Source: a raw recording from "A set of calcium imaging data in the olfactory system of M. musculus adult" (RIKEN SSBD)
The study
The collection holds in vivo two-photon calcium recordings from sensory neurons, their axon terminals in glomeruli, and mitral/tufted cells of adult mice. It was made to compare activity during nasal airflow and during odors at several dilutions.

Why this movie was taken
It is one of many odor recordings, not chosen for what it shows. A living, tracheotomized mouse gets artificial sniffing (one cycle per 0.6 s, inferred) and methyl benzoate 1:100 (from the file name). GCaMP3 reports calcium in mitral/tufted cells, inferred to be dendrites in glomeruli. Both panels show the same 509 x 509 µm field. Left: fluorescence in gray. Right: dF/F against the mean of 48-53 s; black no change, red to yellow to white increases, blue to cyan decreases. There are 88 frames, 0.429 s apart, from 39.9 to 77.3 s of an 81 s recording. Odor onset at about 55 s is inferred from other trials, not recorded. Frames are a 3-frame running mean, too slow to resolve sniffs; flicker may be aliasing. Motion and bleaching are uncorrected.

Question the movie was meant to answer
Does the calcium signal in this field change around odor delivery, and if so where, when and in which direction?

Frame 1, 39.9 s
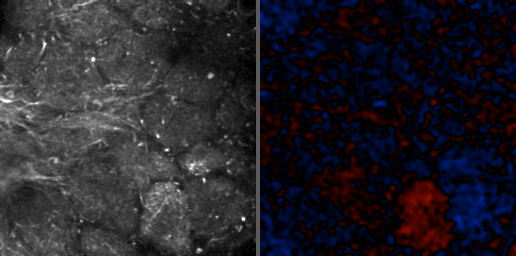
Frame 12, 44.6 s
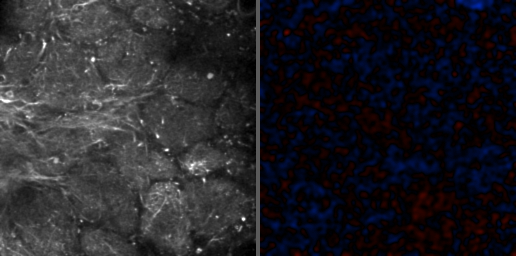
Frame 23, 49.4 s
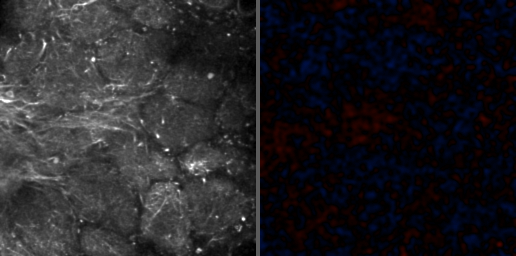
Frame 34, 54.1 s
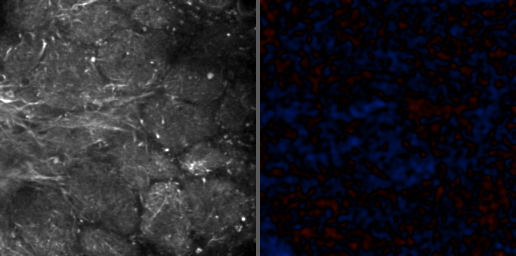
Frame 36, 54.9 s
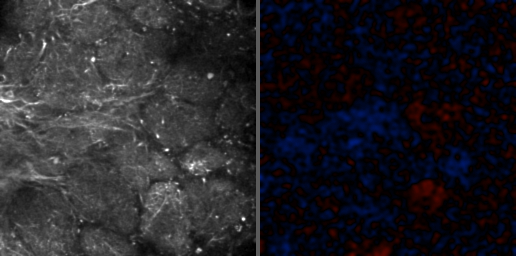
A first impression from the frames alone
Pulses at the sniff alias period change phase relation during odor. Seen: weak pulses about 1.5 s apart in the tuft-rich glomerulus before, during and after odor; the neighbour tends to oppose it before odor and to pulse with it during odor (notes; confirmed across trials in the summary). Follows from sampling: a 0.6 s cycle sampled every 0.429 s aliases to about 1.5 s, and a three-frame mean passes about 19% of it. The strong first frame (tuft-rich high, neighbour low) is what a less averaged frame would show, so hidden modulation may be considerably larger than displayed. Both glomeruli lie at the same depth of the scan, so scan timing cannot shift them apart. Inference: odor changes when in the sniff the neighbour is driven.

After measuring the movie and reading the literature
Odor flips one glomerulus's sniff-locked rhythm
In three of three repeats in one mouse brain field, one smell-processing unit pulsed opposite to its neighbor during clean-air sniffing, then in step with it while methyl benzoate was apparently being delivered.

What cannot be tested comes first: there is no sniff trigger, odor-valve trace, air-only trial or fast scan for this field. The link to odor therefore rests on timing, and the mechanism is inferred.

Each glomerulus in the olfactory bulb holds the dendrites of mitral and tufted cells tied to one receptor. With air drawn rhythmically through the nose, some brighten and dim with each sniff. Sampling every 0.429 s turns a 0.6 s sniff into a slow 1.5 s ripple, and the 3-frame mean cuts it to 19%.

The ripple is there: before odor the tuft-rich glomerulus and its late-building neighbor peak at 0.656-0.665 Hz in 3 of 3 trials. It is the sniff undersampled. Lower rows are scanned later, and phase falls by 0.83-1.11 deg per row, close to the 1.00 expected at 1.67 Hz; a true slow rhythm would rise. The less averaged first and last frames follow prediction with slope 0.94, though only roughly (r=0.82; one key value is -10.3 against -6.1). The reader was right that hidden modulation is several times larger.

The phase relation also changes. Late against tuft is -178, 179, 179 deg before odor and 9, -3, 4 deg during it (p=0.0002 by phase randomization). Motion is at most 0.004 pixel, and the far side of the glomerulus behaves alike, against spilled light. Averaging treats both glomeruli and epochs equally and cannot flip one. Against a clean picture: phase is unreadable during the rise, early odor windows scatter from -24 to 10 deg, the tuft reference drifts 20-26 deg, and the pulse is too weak afterward to see recovery.

The claim covers one glomerulus. Of 16 regions, 3 pulse reliably in both epochs of all trials: the reference, the late one, which flips, and a small one, which moves 35-53 deg.

The reader inferred that odor changes when in the sniff the neighbor is driven. This is partly supported. A change of sign would also look like half a cycle. A second-harmonic test leans to a time shift (93 deg in the late glomerulus against 87 in the tuft before odor, where inversion predicts a reversal), but the harmonic is weak in single trials (SNR 0.3-1.1) and a shared waveform is assumed.

The kind of effect is known. PMC7378796 reports a smaller odor-driven phase advance in putative mitral cells. The likely source, Iwata et al. 2017, has phase coding of odor on an airflow rhythm as its title; I could not open it. What may be left as new is the near-half-cycle reversal between two neighbors in one field.

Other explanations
1. Noise or trend residue: surrogates, trend orders 2-5, 3/3 trials speak against. <2%.
2. Brain motion: image shift at the alias frequency 0.001-0.004 px; phase maps fill glomeruli rather than pairing at edges. <2%.
3. Light spill from the tuft glomerulus: opposite phases meet at a sharp border before odor; tuft amplitude goes from 3.2-3.4 to 3.7-4.0% only; far sub-ROI same phase. <3%.
4. Averaging, projection or excerpting: no projection is used (single plane). The 3-frame mean has the same positive gain (0.188) for both glomeruli and both epochs, so it shrinks pulses but cannot flip one. Both ROIs share scan rows. The excerpt's edge frames are excluded from the fits. Undersampling does create the apparent 1.5 s period and reverses the direction of phase, but 180 stays 180. <1%.
5. True 1.5 s oscillation: row gradient has the wrong sign for it. ~1%.
6. Airflow or device change with odor: a common change cannot move late by about 175 deg and small by 35-53; a change acting on one glomerulus is not excluded. <3%.
7. Polarity reversal versus time shift: unresolved, 40:60.

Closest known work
Nearest opened: PMC7378796. Excitatory odors advance putative mitral-cell firing from 268.6 to 206.7 ms after inhalation, attributed to odor drive overcoming baseline inhibition; putative tufted cells do not shift. Same: odor changes sniff phase from an air baseline. Differs: cellular electrophysiology, about 60 ms rather than about half a cycle. Left as new after it: only a near-180 deg reversal between two neighboring glomeruli, in one field.
Iwata et al. 2017 (no PMC id, not opened): title matches the general phenomenon and may remove even that.
PMC6597857 (opened passages): artificial inhalation, two-photon M/T imaging; clean-air inhalation can suppress; polarity varies among cells. No air-to-odor flip in passages read; 0.25 Hz inhalation.
PMC8059884 (opened passages): glomerulus- and odorant-specific input latency; no reversal in passages read.
PMC12236928 (opened passages): outputs of late-activated glomeruli are often inhibited early in odor delivery; no clean-air antiphase in passages read.
PMC3027679 (opened passages): airflow rate reshapes M/T odor responses in rat.
PMC6306510 (opened passages): says sniff modulation is mainly peripheral, citing Iwata 2017.

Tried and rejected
Fits over frames 43-64, which include the rise, give noisier phase; frames 47-64 used. My earlier statement that polarity reversal is at least as likely as a shift is withdrawn after the second-harmonic test, which leans the other way but is weak. My earlier statement about many other glomeruli is narrowed: 13 of 16 regions fail SNR>3 in some trial or epoch; fib (28-52 deg) and TL (-8 to 10 deg) just fail; BL and B have no reliable baseline pulse; tri loses its pulse during odor; top2 changes by -21 to -91 deg without a reliable baseline. Motion, spill, noise and a true slow rhythm rejected. Ten searches did not return the likely source paper.

